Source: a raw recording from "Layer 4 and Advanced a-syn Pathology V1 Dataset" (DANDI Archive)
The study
Alpha-synuclein preformed fibrils, which seed Lewy-like aggregates, were injected into mouse primary visual cortex (V1), and neuronal calcium was imaged in vivo: layer 4 in Scnn1a-Cre:GCaMP8s mice at 3-6 months, and advanced pathology in Thy1-jRGECO1a mice at 11-13 months.

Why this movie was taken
It is one of many runs collected to follow V1 activity. It is a spontaneous run in live Thy1-jRGECO1a mouse 1161, 12 months after injection; the file does not say whether fibrils or control was injected. Two-photon imaging of jRGECO1a, a red calcium indicator in excitatory neurons that brightens when they fire; it does not label aggregates. Left: fluorescence, fixed contrast. Right: the same field as dF/F above each pixel's 30th percentile in this clip, black 0% to white +33%; fine speckle is noise, embossed edges are tissue motion. The clip runs 0-59.6 s, 150 frames about 0.4 s apart, each averaging 4 raw frames (1988-2587 of 3000, 10 Hz), so brief events are blurred. Frames were rigidly aligned and smoothed in space and time; bleaching was not corrected. Scale not recorded; the picture may be rotated or mirrored. The excerpt was not chosen for what it shows and may be uneventful.

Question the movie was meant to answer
Without a stated visual stimulus, does neuronal calcium change in this field during the minute, and if so where, when and how synchronously?

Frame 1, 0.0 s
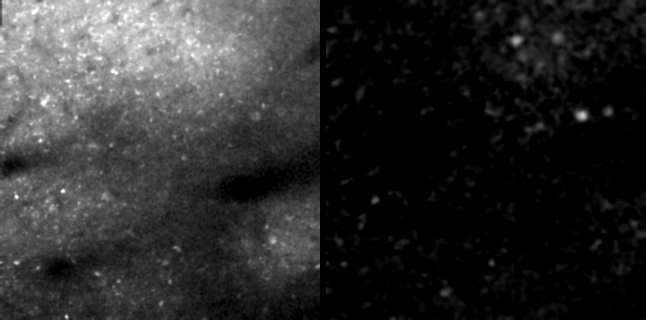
Excitatory neurons of mouse primary visual cortex are being watched here through jRGECO1a, which brightens when spikes open voltage-gated channels and calcium enters. Somata and the surrounding neuropil of dendrites and axons both contribute signal. Even without a stated stimulus, cortical neurons fire through recurrent and thalamic drive shaped by inhibition and arousal; the question is how sparse or synchronous that firing is in an old brain, where alpha-synuclein aggregates, if fibrils were injected, could disturb it. The indicator does not show aggregates, and the treatment is unknown.

The tissue contains diffusely bright neuropil crossed by dark, elongated zones, probably blood vessels or their shadows. Many tiny, intense puncta are scattered through it; in a mouse this age they could be lipofuscin or indicator accumulated in lysosomes, so their brightness is not evidence of firing.

At this moment the network is mostly quiet, with a few cells active. Two compact calcium elevations coincide with faint, round cell bodies beside the large vessel shadow, and two more sit within a weak haze in the brighter neuropil, perhaps local population activity. The close-up region is nearly silent: its one small, weak spot could be a process or noise. One frame cannot tell whether these signals are rising or decaying.

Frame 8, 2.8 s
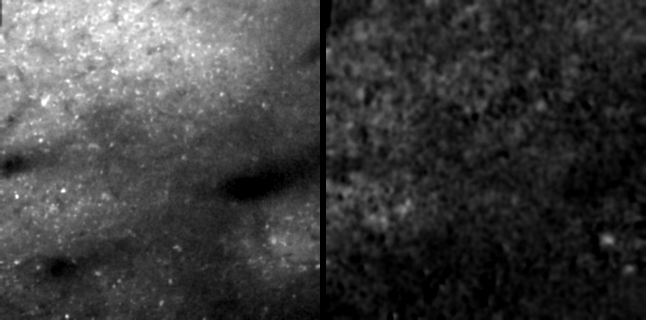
Excitatory neurons fire in a staggered sequence here, on top of a diffuse calcium signal that rises and falls across the field. The pair beside the large vessel shadow is already declining at the start and fades over about 2 s. In V1 of Thy1-jRGECO1a mice the indicator's own half-decay is only 0.11-0.18 s [PMC6181368], so a fade this slow probably means that firing tapered off rather than stopping at once. Meanwhile, the weak spot between the two left-hand vessel shadows strengthens through 0.8 s and is gone by 1.6 s. That persistence makes noise less likely, although a dark edge leaves some motion possible. A nearby spot, faint at 0.8 s, outlasts it through 2.8 s. Two more, probably cells, become active in the lower-right neuropil patch, one by 2.0 s and the other by 2.8 s.

The diffuse signal rises by 0.8 s, nearly vanishes by 1.6 to 2.0 s, then returns, strongest on the left. The inert bright puncta and the fine tissue texture stay almost constant through such swings, so shared synaptic drive to dendrites and axons explains them better than axial brain movement. Synchrony among somata is not evident.

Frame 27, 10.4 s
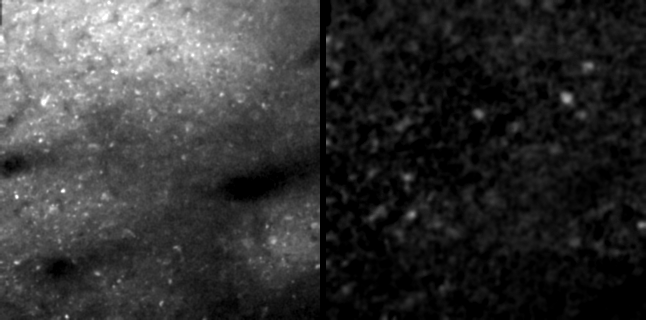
Activity shifts between small groups of neurons, and each group brightens within a regional rise of the neuropil. A cell in the upper-left neuropil fires at 4.4-4.8 s, and around 5.2 s several compact calcium rises appear beside and below the upper-left vessel shadow. One probable soma between the two left-hand shadows produces the strongest transient so far, high from 6.0 to 7.2 s, where a weaker spot was seen at 2.8 s, so that cell is probably firing again, this time in a sustained burst. It is nearly back to baseline by 8.0 s. A looser group above the large vessel shadow is then active from 8.4 to 9.2 s; at 10.4 s one member persists, dimmer, while neighbours have newly brightened. Another spot, in the centre of the upper neuropil, appears at 4.8-5.2 s, vanishes, and returns at 10.0-10.4 s.

The diffuse signal stays high from 6.0 to 7.2 s, drops by 8.0 s, peaks again at 8.8 s, then falls. It is brightest around the bursting soma at 6.4 s and around the upper-right group at 8.8 s, as expected if cells and their local neuropil share synaptic input. Active cells standing out at 10.4 s against a low background show that the two signals can separate.

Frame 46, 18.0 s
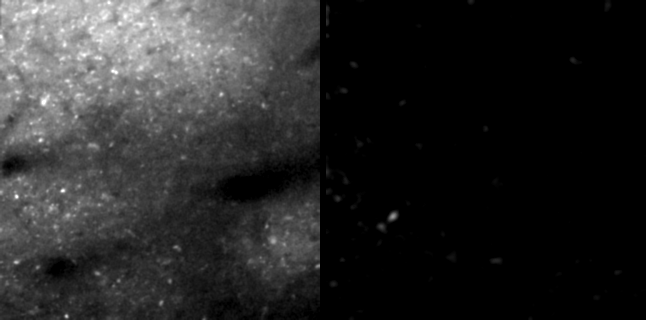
Neurons again fire in small, changing groups, and some are repeatedly recruited. At 15.2-15.6 s, two neighbours above the large vessel shadow and a third cell in the central upper neuropil brighten together, at the same three sites as at 10.0-10.4 s. The neighbours were quiet in between, but the central cell also fired at 12.4 s, so membership is loose. The neighbour that was weaker at 10.4 s now dominates, shows as a round soma in the raw fluorescence, and is the brighter cell of the pair seen at 0 s. It stays high until 16.4 s, after its partner has faded. Shared local input could re-engage this trio. By 16.8 s both have nearly faded while other cells rise in the upper-left neuropil.

Between the left-hand shadows, one small spot is active at 13.6-14.4 s, absent at 15.6 s and back at 17.6-18.0 s with a weaker neighbour. No round body matches it, and the tissue texture briefly softens at 17.2-17.6 s, so movement may contribute.

The diffuse signal swings wider and faster: almost absent at 11.6 s, high at 12.8 and 16.8 s, and nearly gone at 18.0 s. Apart from that brief softening, texture is preserved, so most of these swings are probably shared rises and lulls in neuropil activity.

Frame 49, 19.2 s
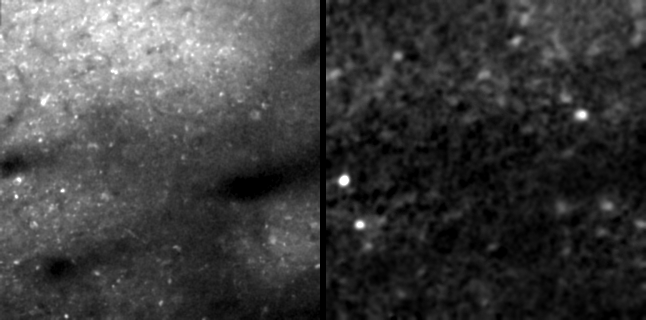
Several widely separated neurons become active almost together, the closest to synchronous firing so far. A cell just below the upper-left vessel shadow leads, already bright at 18.4 s. Another between the left-hand shadows and a third above the large vessel shadow are faint then, but strong by 18.8 s; temporal smoothing could account for the faint signals, so the lead is at most about 0.4 s. All three stay bright at 19.2 s and match compact bodies in the raw fluorescence, so bursts in somata are likely. The third is the soma that fired at 0 and 16.0 s, now recruited with different partners. Two weaker, blurrier rises accompany them beneath the large vessel shadow. The spot active between the left-hand shadows at 18.0 s fades as its neighbour rises, so recruitment remains selective.

The diffuse signal recovers only from 18.8 s, after the first cell, and rises most in the upper neuropil. The fine texture of the tissue is unchanged between 18.4 and 19.2 s, so a shift in focus is unlikely to have created the coincidence. Shared recurrent input or an arousal shift engaging both cells and neuropil is the better explanation.

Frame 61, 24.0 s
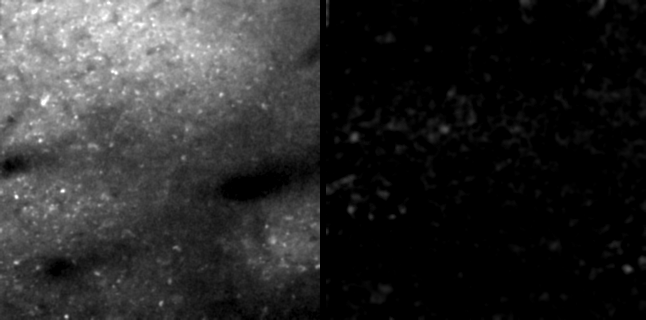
The three neurons that rose together at 19.2 s now separate as they recover. Two are strongly dimmed by 20.0 s, while the cell below the upper-left vessel shadow stays bright, fades by 20.8 s and is gone by 21.6 s. It led the group and outlasts it, so it probably fired a longer burst; its independent decay argues against focus producing the group. It brightens weakly again at 23.2 s, probably from a smaller burst.

Activity also moves to the lower-right neuropil. A cell at the field's edge flares at 21.6-22.0 s together with one just inside it, and another, faint at 22.4 s, strengthens by 22.8-23.2 s. This last cell shows a ring-like body in the raw tissue, as expected of a soma whose nucleus excludes indicator.

By 24.0 s, the diffuse signal has fallen across the field while the fine texture is preserved, which favours a shared lull in neuropil activity over axial movement. The ring-like cell fades over the same 0.8 s, and it does so relative to its surroundings, so its own firing has stopped and its calcium has cleared.

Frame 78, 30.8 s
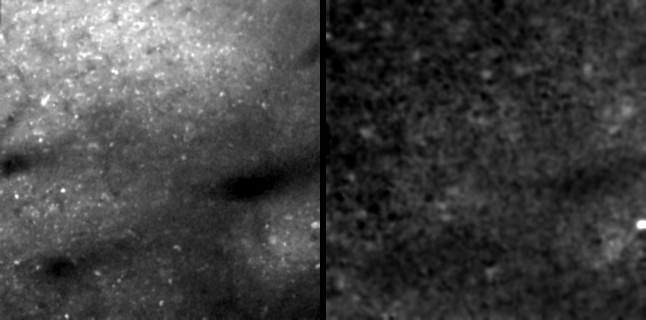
The network drops into its deepest lull so far and then rebounds with one neuron leading. From 28.4 to 30.0 s the diffuse signal sinks across the whole field, to about 12% below baseline, and compact signals almost vanish. By 30.8 s it is well above baseline again. The tissue texture is nearly the same at both extremes, so a shared pause and return of neuropil activity is more likely than axial movement; in other cortex, neuropil calcium follows the local field potential [PMC9950142].

On this rebound, a neuron at the outer edge of the lower-right neuropil patch fires a strong burst, probably several spikes whose calcium adds up faster than pumps can clear it. Its compact body is silent at 29.6 s, faint at 30.4 s, and by 30.8 s reaches the top of the dF/F scale and stands out in the raw tissue. No other soma matches it yet; only weak, hazy rises accompany it in the patch beside it and above the large vessel shadow.

Before that, activity is sparse: a cell above the upper-left vessel shadow is active at 25.2-25.6 s, a weak spot between the left-hand shadows at 26.8-27.2 s, and one in the upper neuropil at 28.0 s, between smaller dips and partial recoveries of the diffuse signal.

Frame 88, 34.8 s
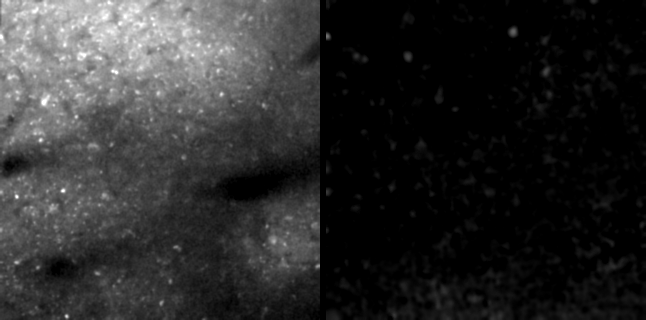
The burst at the outer edge of the lower-right patch recruits company and then decays. The diffuse signal peaks at 31.2 s, a swing of over 20% from its low 1.2 s earlier, and by 31.6 s an adjacent cell and another between the left-hand shadows have joined the edge neuron at high calcium. The edge cell stays bright at 32.0 s even though the surrounding signal has collapsed, so its calcium is its own. By 32.8 s it is nearly dark, as expected when firing stops and calcium is pumped out.

Activity then moves to the pair above the large vessel shadow, faint at 32.8 s, strong at 33.6 s and fading together by 34.0 s. The central upper cell fires with them, peaking at 33.2 s, so the trio of 10.4 and 15.6 s has reassembled. Shared local input probably drives it. A cell in the upper neuropil rises at 34.0 s and persists at 34.8 s.

The diffuse signal falls on the right before the left, recovers by 33.6 s, then nearly vanishes at 34.8 s. Texture is equally preserved on both sides as it falls, so regional differences in neuropil drive explain the sequence better than a tilt. The pair also fades relative to its surroundings, so its disappearance is not just masking.

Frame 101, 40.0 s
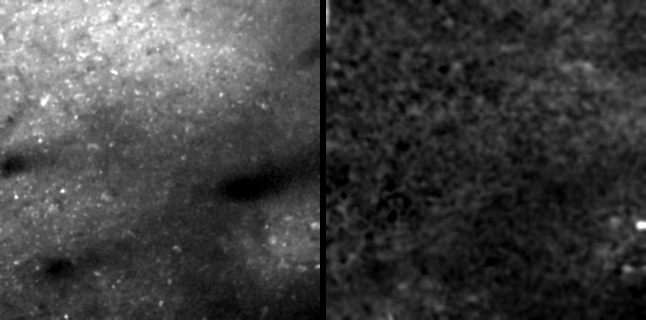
The edge neuron beside the lower-right patch fires a second strong burst, at the same site and with the same body as its burst at 30.8 s. It gave a weak signal at 36.4 s and was dark at 39.2 s, then reached the top of the dF/F scale at 40.0 s as its body brightened in the raw tissue. A lower neighbour, strongly active at 37.6 s, is weakly active again, so local input may be re-engaging this corner.

Before that, activity moves through the upper neuropil. Several separate cells rise at 35.6 s and are largely gone by 36.4 s, when the central upper cell, this time without its usual partners, and one between the left-hand shadows are active. The cell seen at 34.8 s returns faintly at 37.6 s.

At 38.4 s nearly all signal vanishes, then floods back by 40.0 s, a rise of about 14%. The fine texture of the tissue barely changes across it, so a lull in neuropil activity followed by shared re-activation is more likely than axial movement. As at 30.8 s, the edge neuron bursts on the upswing after a lull, which suggests that a common drive reaches both.

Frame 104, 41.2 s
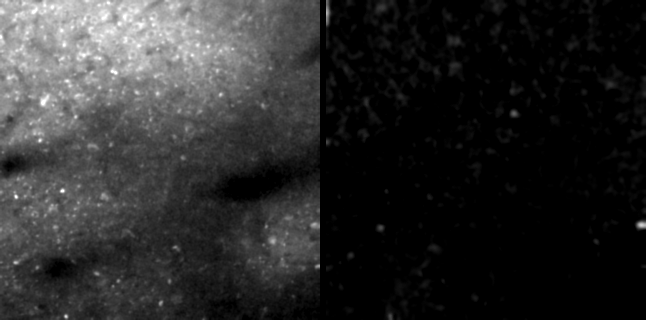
The neuron at the edge of the lower-right patch holds its calcium high while the signal around it collapses. It stays near the top of the dF/F scale through 40.8 s and only looks slightly dimmer at 41.2 s. With an indicator half-decay of 0.2 s or less in this type of mouse [PMC6181368], calcium held for over a second is best explained by continued firing rather than slow release of the indicator. Its lower neighbour brightens a little at 40.4 s, then fades and is gone by 41.2 s, so the two cells share their onset but not their duration.

Elsewhere, two cells in the upper neuropil peak weakly at 40.4 s. One lingers at 40.8 s, and both are nearly gone at 41.2 s. By then, two different small spots have appeared, one above the large vessel shadow and one between the left-hand shadows, so recruitment continues to shift.

The diffuse signal falls mostly within 0.4 s, with the upper-left retaining the most. The tissue texture keeps its pattern, so jointly ending neuropil activity explains the fall better than axial movement.

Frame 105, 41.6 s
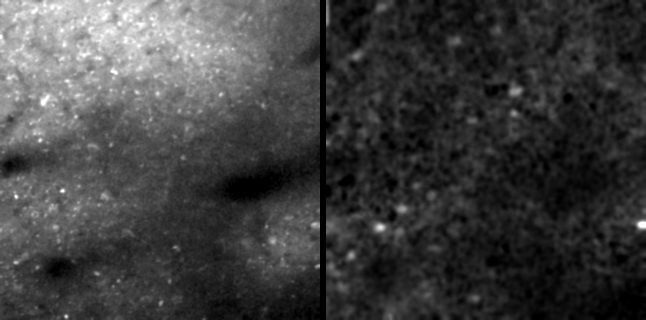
A small cluster of neurons between the two left-hand shadows becomes more active, led by the cell that was faint at 41.2 s. In 0.4 s its compact signal climbs to near the top of the dF/F scale, and a neighbour, undetected before, joins it; a third spot nearby also strengthens. Shared local input could recruit them. The surrounding tissue rises by about 7% in the same step, and both the leader and its neighbour exceed that, while the third spot could be partly the common lift.

The edge neuron beside the lower-right patch remains near the top of the scale 1.6 s after its burst appeared, so firing has probably continued. In the upper neuropil, one cell brightens while the spot just below it gains little despite the lift, suggesting that its calcium is falling.

The diffuse signal returns within one frame almost everywhere, probably as shared drive to dendrites and axons, since axial movement would be expected to change the fine tissue texture as well.

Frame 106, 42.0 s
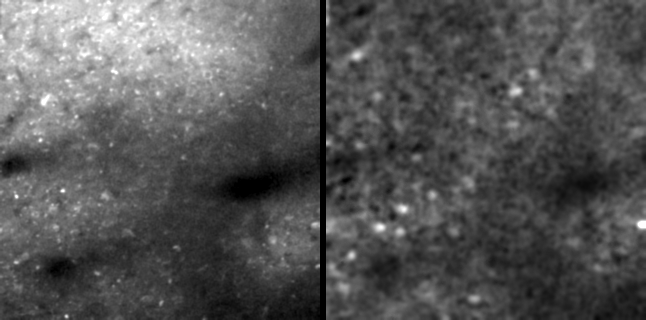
More neurons join the small cluster between the left-hand shadows as neuropil activity climbs to its highest level so far. The second cell now matches the leader, which has stopped climbing despite a rising background, so the leader's firing may be easing as its neighbour's burst builds. A third spot beside them, barely visible at 41.6 s, is now distinct. This staggered gain suggests shared local input, with excitation between the cells possible. Other compact rises appear in the upper-left neuropil and below the left-hand shadows, making this one of the more widely recruited moments.

In the upper neuropil, the cell already active at 41.6 s strengthens and a neighbour emerges next to it, while the spot just below has largely faded into the lifted background. That supports the earlier suggestion that its calcium was falling. A weak patch appearing slightly lower is too close to the haze to assign to a cell.

The edge neuron beside the lower-right patch stays near the top of the scale. The diffuse signal is now about 14% above its level at 41.2 s and rises over most of the field, with tissue texture preserved, so shared neuropil drive is the likely source; the cluster's uneven changes need cell-specific activity as well.

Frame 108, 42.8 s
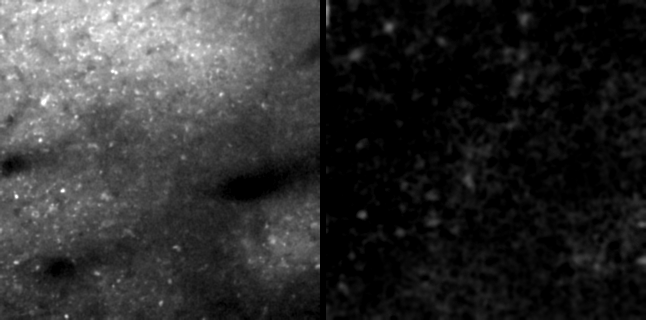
The two strongest neurons of the cluster between the left-hand shadows stop firing and clear their calcium first. By 42.4 s one has almost merged with the haze and the other is clearly dimmer, while the surrounding signal falls only modestly and their weaker neighbours hold up better. Cells recruited nearly together therefore end separately, as expected of brief, independently terminating bursts.

The edge neuron beside the lower-right patch is still strong at 42.4 s but almost gone at 42.8 s. It stayed bright through the similar background collapse at 41.2 s, and it now dims relative to its surroundings too, so its burst of more than 2 s has ended and its calcium is being cleared.

At 42.8 s the diffuse signal falls by about 9% within one frame while the fine texture is unchanged, so neuropil activity has probably subsided across the field at once. Against it, different compact spots stand out, one left of the fading cluster and another in the upper-left neuropil. These could be newly active cells, more easily seen as the haze clears.

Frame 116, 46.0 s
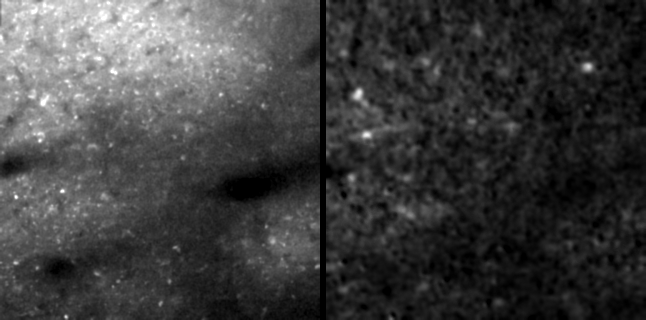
Neurons keep firing in brief, staggered bursts at scattered sites. The spot left of the fading cluster strengthens at 43.2 s while almost all other signal vanishes, peaks at 43.6 s, is still bright at 44.0 s and is gone by 44.4 s, so it was probably a real somatic burst. A cell below the left-hand shadows bursts over the same 0.8 s, a distant partner at a time of low neuropil activity. Another cell between the left-hand shadows peaks near 44.4 s and lingers weakly to 46.0 s. One in the upper-left neuropil outlasts the 44.8 s background collapse, then fades.

At 45.6 s a cell on the far side of the upper neuropil bursts without an equal partner and is still strong at 46.0 s; the same site was active at 8.8 s and weakly at 40.4 s. By then two spots above the upper-left vessel shadow have climbed together from weak signals, suggesting shared local input. A faint line from the lower one may be an active dendrite, but the tissue is displaced slightly sideways here, so motion near bright puncta is also possible.

The diffuse signal falls and returns twice without matching these bursts, so single cells can fire strongly while the neuropil is quiet.

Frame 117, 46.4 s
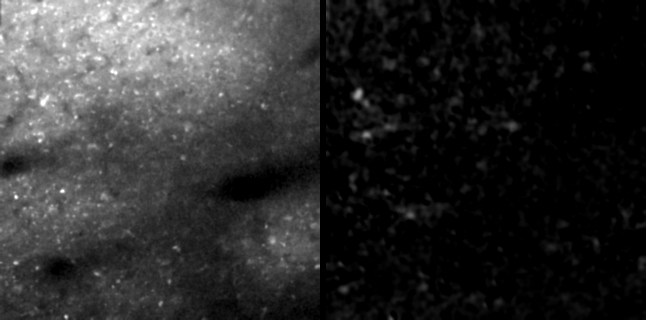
The neuron on the far side of the upper neuropil ends its burst first. It was strong at 46.0 s and is only a faint trace by 46.4 s, a much larger loss than in the surrounding tissue, so its firing has probably stopped and calcium is being cleared.

The two cells above the upper-left vessel shadow, which climbed together, begin to separate. The upper one stays clearly bright and loses about as much as its background, so its calcium is probably still high. The lower one dims more, suggesting that its burst is ending sooner. The faint line beside it breaks up, leaving one weak patch along its course, so an active dendrite remains unproven.

A small spot in the mid-field and another between the left-hand shadows barely change while the background falls, so calcium may be holding or rising there.

The diffuse signal drops within one frame, leaving most in the upper-left. A fall in shared neuropil drive probably explains this, as such drops elsewhere in the recording leave the tissue texture unchanged.

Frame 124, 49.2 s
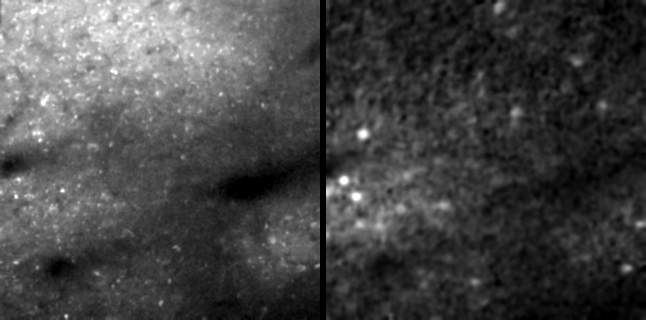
Neurons around the upper-left vessel shadow are recruited in a staggered local burst. A cell just above the shadow, at or beside the lower member of the earlier pair, rises at 48.4 s. One below the shadow, faint then, is strong by 48.8 s. A third next to it, barely visible at 48.8 s, is near the top of the dF/F scale at 49.2 s; this is the site that led the group at 18.4 s. The neuropil between the left-hand shadows climbs about twice as much as on the far side of the field, centred where the cells fire, so shared local input is probable. The compact rises far exceed that haze.

Before this, a cell between the left-hand shadows fires at 47.6 s, and two at the outer edge of the upper neuropil are active at 48.0 s. One of these is gone by 48.8 s; the other, visible as a round body in the raw tissue, dims only at 49.2 s, despite rising background.

The upper cell of the earlier pair stays absent after the near-total collapse at 46.8 s recovers, so its calcium has probably cleared rather than merely being masked.

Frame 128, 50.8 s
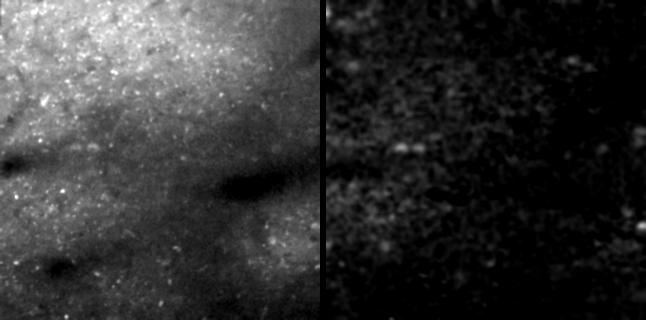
The local burst around the upper-left vessel shadow ends cell by cell, as firing stops and calcium is cleared. The neuron above the shadow, first to rise, drops sharply by 49.6 s, leaving a weaker spot beside it that lasts to 50.0 s. Below the shadow, the cell recruited second dims at 49.6 s and merges with the haze by 50.0 s; its neighbour, recruited last, peaks at 49.6 s, stays bright longest and disappears by 50.4 s. The cells therefore end in the order in which they started, each after about a second. The first two losses occur while the haze is still high, so masking cannot explain them.

Two adjacent spots just beyond that shadow, visible as bodies in the raw tissue, emerge faintly at 50.0 s. One leads at 50.4 s and the other by 50.8 s, despite falling background. Activity may be passing to them, but their rise is slow and the tissue is becoming slightly crisper, so focus may contribute. The edge neuron beside the lower-right patch also strengthens from 50.4 s, as a lower neighbour fades.

The diffuse signal collapses from 50.4 s but persists longest around the site of the local burst, which fits neuropil activity outlasting there.

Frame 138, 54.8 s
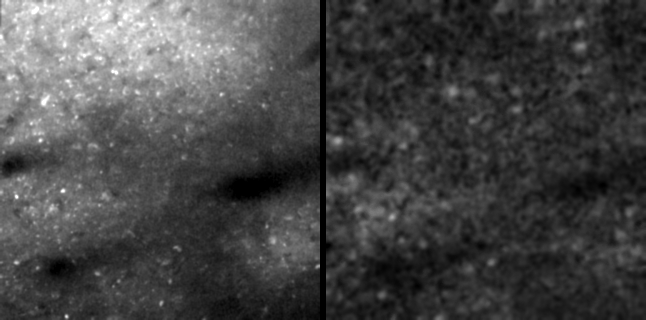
Neurons keep firing in small, staggered groups, but few bursts dominate. The edge neuron beside the lower-right patch is silent by 51.6 s, when a cell below that patch is active. That cell holds through 52.0 s and is gone by 52.8 s, so activity may have passed between neighbours here. A cell in the upper-left neuropil brightens at 52.0 s and is strong through 52.8 s. A few small spots between the left-hand shadows strengthen from 51.6 to 52.8 s, perhaps through shared local input. A cell in the upper neuropil stands out at 52.8 s and again at 54.8 s, but cannot be followed in between.

The pair just beyond the upper-left vessel shadow dims by 52.0 s, then one member brightens at 52.8 s, traces persist at 54.0 s, and both are faint at 54.8 s. This slow course of about 4 s, while the tissue is slightly crisper than average, means that focus probably contributes, although their unequal changes still suggest some firing.

The diffuse signal is lost by 53.6 s and returns within 0.4 s at 54.8 s, with the tissue pattern unchanged across the jump, favouring a shared lull and return of neuropil activity.

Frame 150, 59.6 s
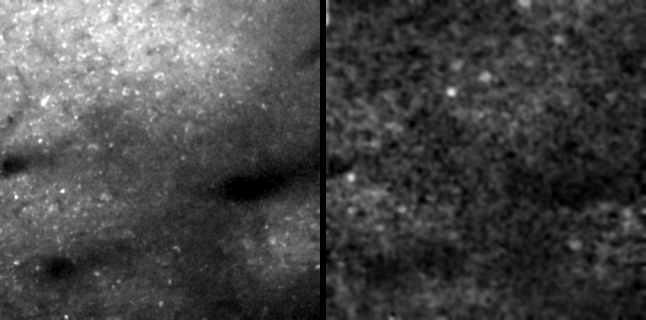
Excitatory neurons keep firing in brief, local bursts to the end. At 55.6 s two neighbours between the left-hand shadows and the soma above the large vessel shadow that fired at 0, 16, 19.2 and 33.6 s are weakly active despite a low background. By 56.0-56.4 s all three are strong, the neighbours near the top of the dF/F scale, and by 57.2 s they have faded. The surrounding neuropil rises with them, reaching its highest level in this interval, so shared drive probably links these distant sites. An upper-neuropil cell then bursts by 57.2 s and holds through 58.0 s while its background falls, so its calcium is clearly its own; it is gone by 58.8 s. The cell seen at 54.8 s, a round body in the raw tissue, returns at 59.6 s with a neighbour. Spots beside the upper-left vessel shadow are less secure, as dark edges suggest motion.

Across the minute, firing of single neurons is sparse and staggered, with small groups sometimes coinciding. The neuropil, by contrast, rises and falls almost in step across the whole field, and compact bursts are about four times commoner in its brightest third of frames than in its dimmest. Tissue texture does not follow these swings, so they probably reflect shared synaptic drive rather than axial movement. Nothing here identifies an effect of alpha-synuclein.

